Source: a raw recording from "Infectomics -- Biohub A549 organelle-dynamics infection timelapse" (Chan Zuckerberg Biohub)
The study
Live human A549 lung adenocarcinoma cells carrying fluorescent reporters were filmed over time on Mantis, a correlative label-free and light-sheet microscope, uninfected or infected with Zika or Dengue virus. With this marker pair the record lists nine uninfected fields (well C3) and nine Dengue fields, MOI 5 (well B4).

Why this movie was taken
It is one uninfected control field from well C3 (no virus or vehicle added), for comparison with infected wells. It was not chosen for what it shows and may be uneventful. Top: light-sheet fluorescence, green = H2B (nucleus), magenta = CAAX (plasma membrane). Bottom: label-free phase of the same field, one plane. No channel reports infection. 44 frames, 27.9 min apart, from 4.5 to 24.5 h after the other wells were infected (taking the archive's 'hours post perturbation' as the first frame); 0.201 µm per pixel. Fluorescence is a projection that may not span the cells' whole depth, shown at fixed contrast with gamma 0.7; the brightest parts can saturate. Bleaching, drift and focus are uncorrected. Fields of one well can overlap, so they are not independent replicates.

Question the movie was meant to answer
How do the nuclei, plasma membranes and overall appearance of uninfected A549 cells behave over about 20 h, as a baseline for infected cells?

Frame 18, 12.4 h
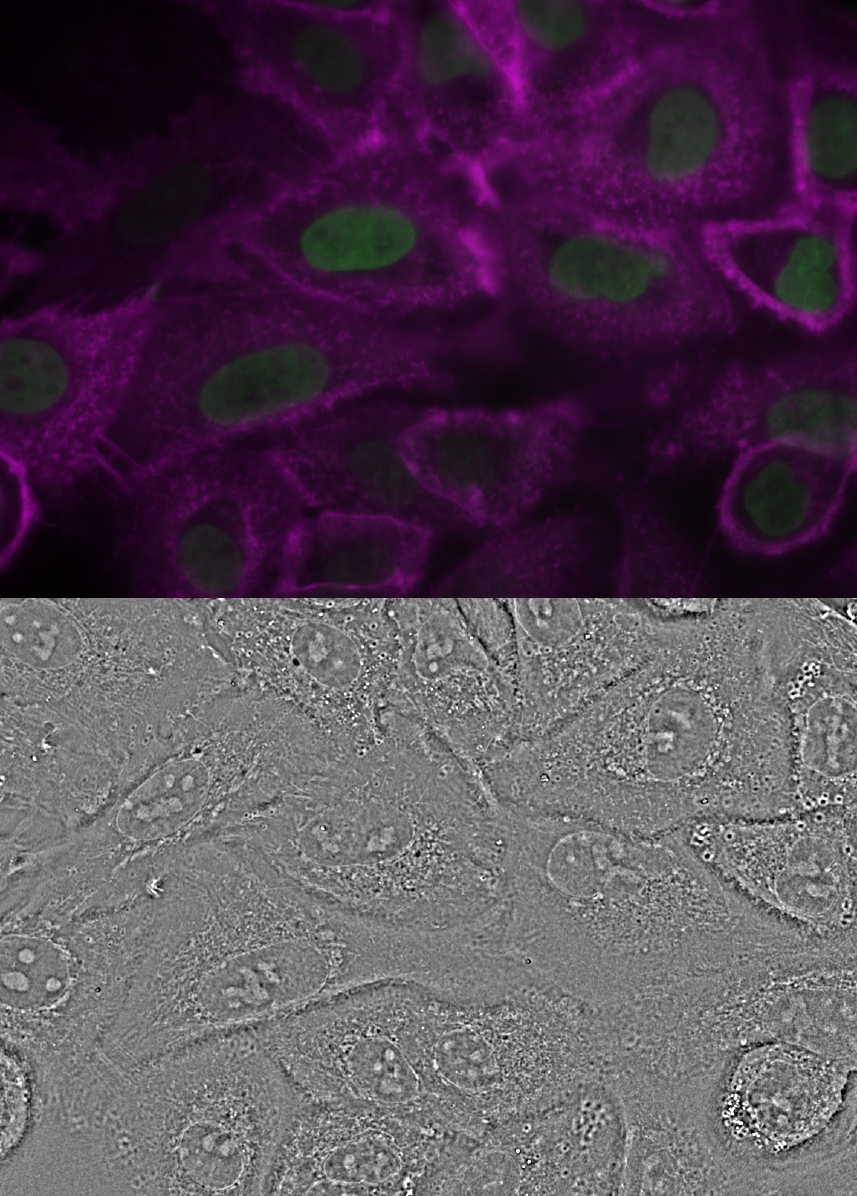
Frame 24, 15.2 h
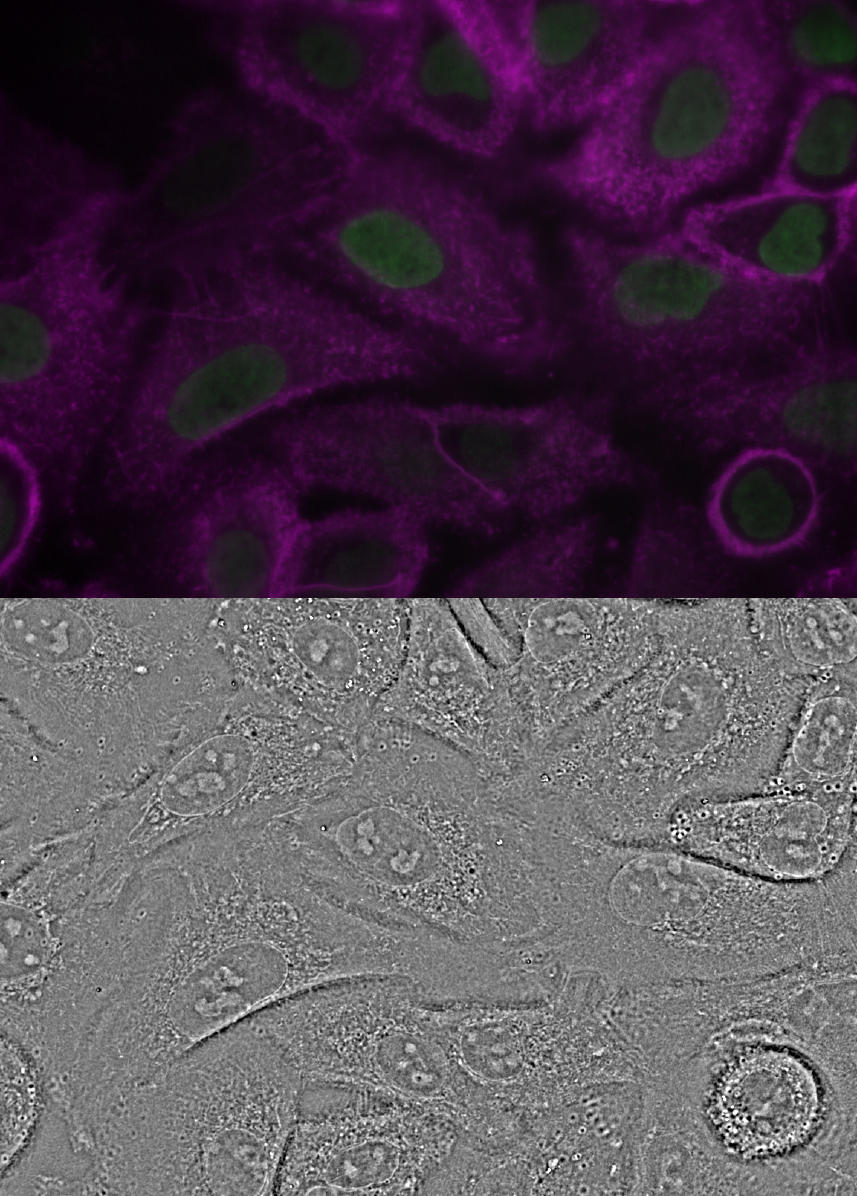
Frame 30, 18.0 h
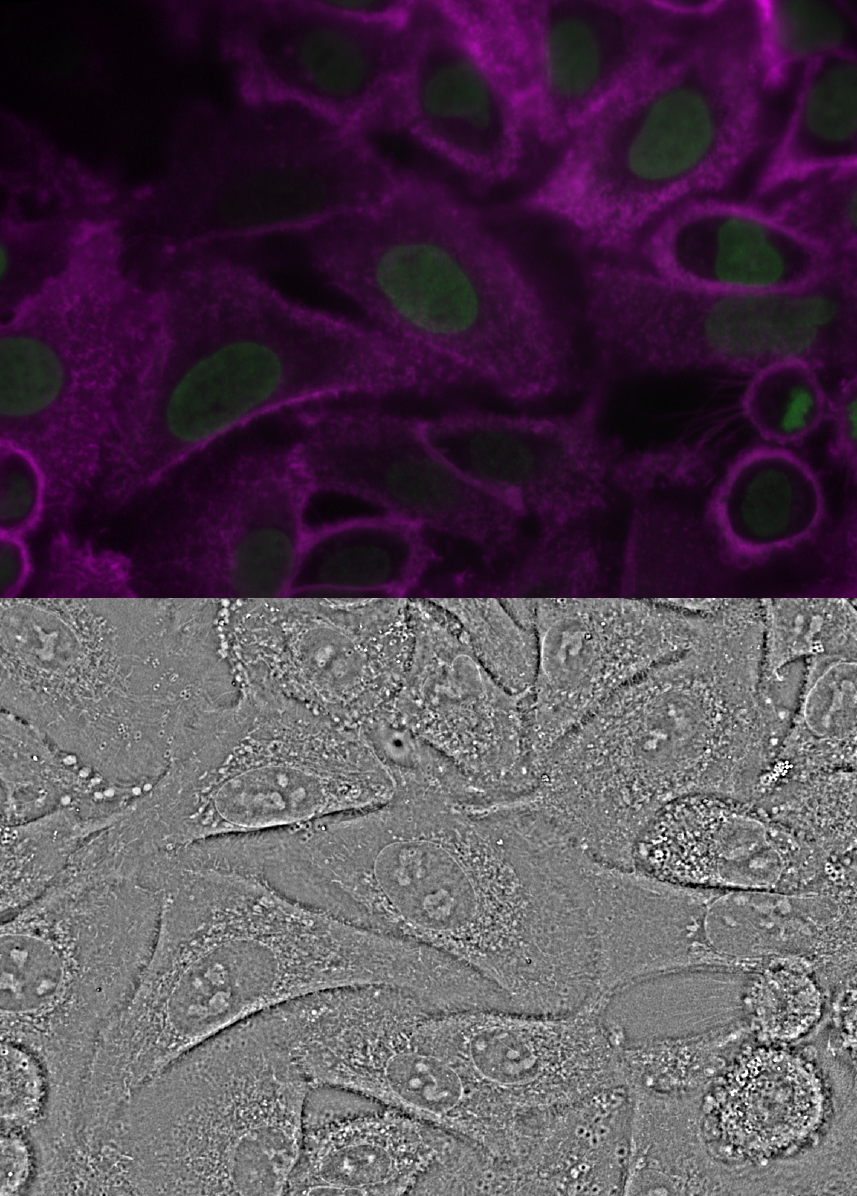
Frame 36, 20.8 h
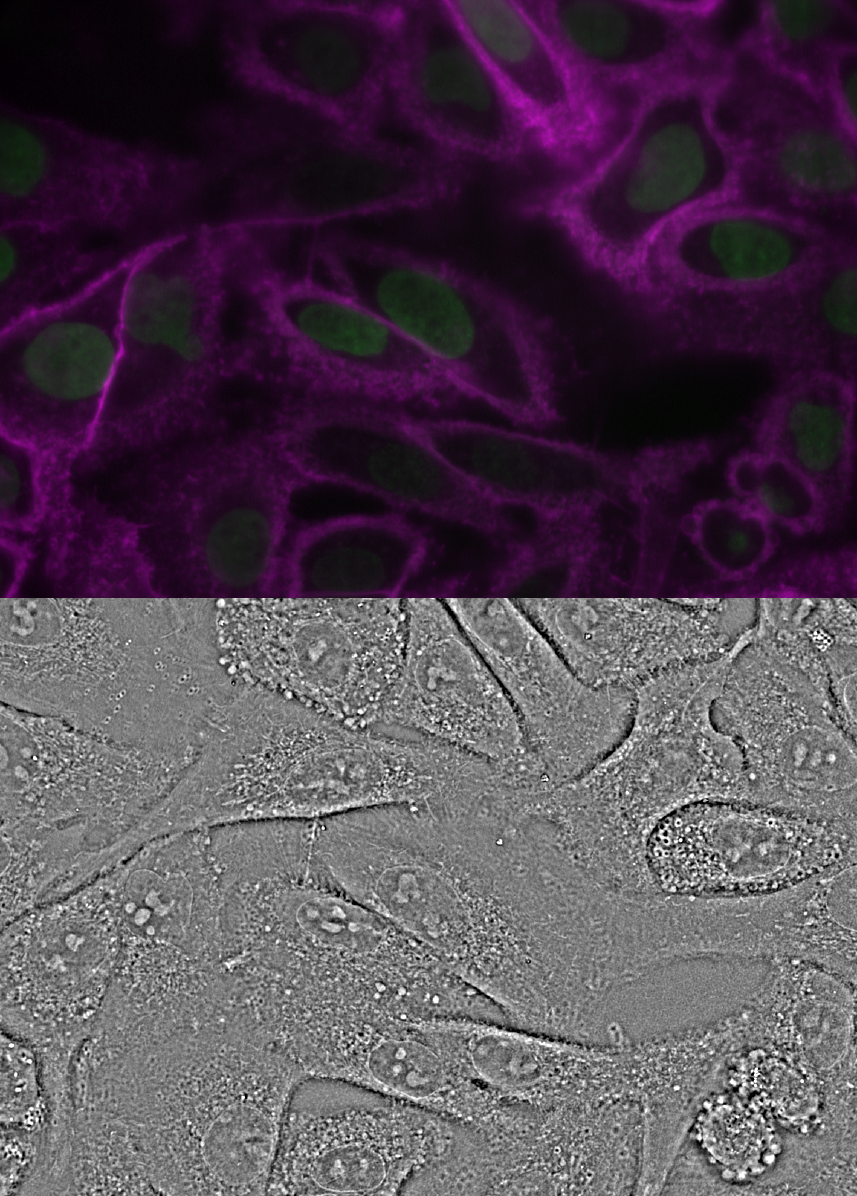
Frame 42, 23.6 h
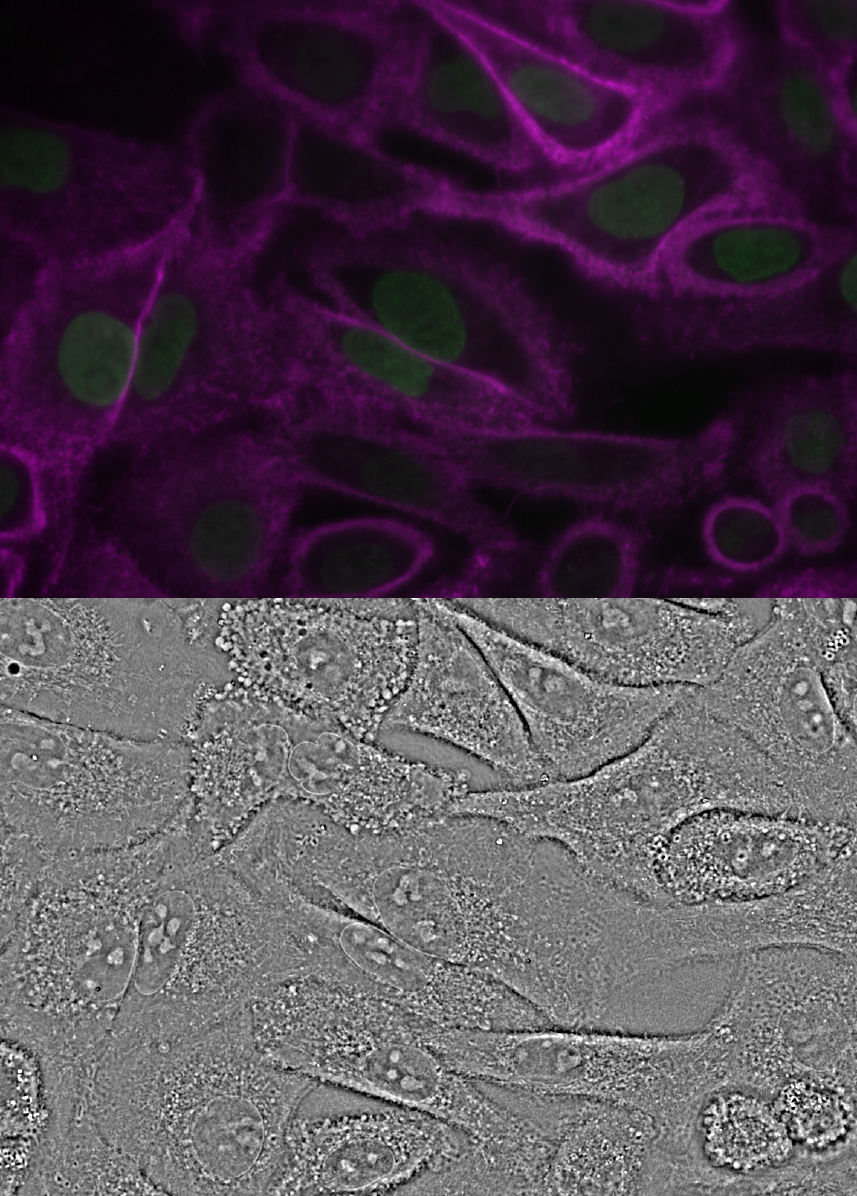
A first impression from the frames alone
A cell rounds about 5 h before its chromatin condenses, divides while rounded, and its daughters never flatten. In the frames the cell is fully rounded by 14.3 h (frame 22) with smooth, uncondensed H2B. Condensed H2B appears only at 19.8 h, two blebbing bodies at 20.8 h, and both daughters are still round with intact CAAX rims at 24.5 h. Other cells in this field round, divide and begin flattening within about 1 h, so here the rounded state is uncoupled from mitosis at both ends. From established knowledge, mitotic rounding normally follows CDK1 activation, while loss of adhesion can round an interphase cell. Inference: the cell carries a lasting adhesion or contractility defect that passes through division to both daughters, or it spends a very long time in G2.

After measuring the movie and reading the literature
A cell rounded hours before it divided
In an uninfected culture, one already compact lung cancer cell became a blebbing ball about five hours before its chromosomes visibly condensed, then divided into two daughters that had still not flattened about 3.7 hours later, when filming ended; the cause was not tested.

What caused this cannot be tested in these movies: there is no reporter for adhesion, actin, cell-cycle stage or death, and no z-stack. What follows is one cell, described against eight others.

Most A549 divisions I followed in this well had a common order. The cell stayed spread until one or two frames before it appeared round with condensed chromosomes, and its daughters were spreading again in one to three frames (8 of 8 divisions in five uninfected fields, chosen for visibility).

The lower-right cell differs. It was compact from the first frame and kept a tail on its right neighbour until 13.8 h. By 14.3 h the tail was gone and the cell was a ball covered in blebs. Nucleoli and a nuclear edge were clear in phase for about the next two hours and fainter after that; H2B stayed uncondensed to 18.9 h. Chromatin was granular at 19.4 h and condensed at 19.8 h, 5.1 and 5.6 h after rounding. The cell had cleaved by 20.8 h. Each daughter rebuilt a nucleus inside an intact rim, and both were still round when filming ended 3.7 h later.

Some measurements are less tidy. H2B texture was slightly above that of other nuclei while the cell was round (0.15-0.18 against 0.13-0.16), and nuclear area and summed H2B fell although the field mean did not. Early compaction, or a nucleus rising partly out of the projected depth, could do that. The rim-irregularity measure was noisy, so the outline is judged mainly by eye. Projection cannot alone explain a change seen in phase too.

The simplest reading, at about even odds, is detachment in interphase with the cell cycle running on. Adhesions shrink through G2, hours before mitosis (PMC6122981), and partial adhesion loss can round an interphase cell (PMC10165398). But the eight comparators remained spread, so ordinary G2 loosening is not sufficient; weak initial attachment or light stress may have added to it. A defect inherited by both daughters is possible but rests on one lineage in one place.

The full sequence appeared in none of five other movies. Parts did: a compact non-dividing cell for 20 h, and a daughter pair still round at 1.9 h. The record has no paper. What remains new is only the length of the delay in one cell. Its practical use is as a caution: a round cell in an uninfected control need be neither mitotic nor dying.

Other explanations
1. Light damage or culture stress causing detachment, about 0.2. For: heavy bleaching; phase SD rises in 5 of 5 uninfected fields (main 26.6 to 34.4; the first value for field 000000 may be lowered by its empty frames). Against: 8 of 8 comparators under the same regime round and respread normally.
2. Lasting contractility or adhesion defect in the lineage (first reader), about 0.15. For: mother compact from frame 1, both daughters round. Against: one lineage; the daughters share one place, so inheritance and position cannot be separated. Test needed: respreading on fresh substrate or ROCK inhibition; cannot be run.
3. Very early mitotic-type cortical activation or prolonged early prophase, about 0.1. For: slightly raised H2B CV, shrinking nucleus, nucleoli fading after frame 26. Against: clear nucleoli in frames 22-26 and granular chromatin only at frame 33. A CDK1 or cyclin B reporter would be needed.
4. Cell sitting on neighbours or partly outside the projected depth, about 0.05 as sole cause. Falling summed H2B fits partial exit; the blebbed round outline in phase as well argues against it alone.
5. Apoptosis: not supported in the filmed window; both daughters have intact rims and nuclei. No caspase dye; later death possible.

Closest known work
Nearest opened: PMC6122981 (opened; HeLa, U2OS). Adhesion complex area falls progressively in G2, with disassembly several hours before mitosis, via inhibitory phosphorylation of CDK1. Same: loosening before mitosis. Left as different: here one A549 cell is wholly round, not only weakly adherent, about 5 h before condensation, and its daughters stay round.
PMC10165398 (opened; HeLa). Partial de-adhesion rounds interphase cells through ROCK and ERM, without Ect2. Differs: Accutase-triggered, and in the passages I read not followed to division.
Abstracts only: PMC4807848, fast rounding stores excess surface in bleb-like protrusions; PMC7614879, oncogenic Ras alters rounding and respreading and severs retraction fibres; PMC12191188, cytokinesis in suspension; PMC5546599, KRAS-mutant A549 grown in long-term low-attachment culture; PMC11493642, A549 holoclone and paraclone subpopulations.

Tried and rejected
Duplicated frames: none. Condensed chromatin already at 14.3 h: rejected for frames 22-26 by phase nucleoli and H2B; a slight early compaction later is not excluded. Apoptotic fragments at 20.8 h: not supported. Projection: the fluorescence may not span the cell's depth, and could produce the falling nuclear area and summed H2B; it could not by itself produce the matching blebbed outline in phase or the later mitosis. Excerpting: all 44 frames were used for the target up to and including division, but other fields were scanned mostly every third frame, so brief events could be missed; daughters' roundness is cut off by the movie's end. Discarded: automatic tracking after frame 38 and the frame-33 segmentation in a check. Dengue field as contrast: unusable. 'All others respread within 1 h': too strong; 1-3 frames in 8 of 8, and a ninth pair still round at 1.9 h.

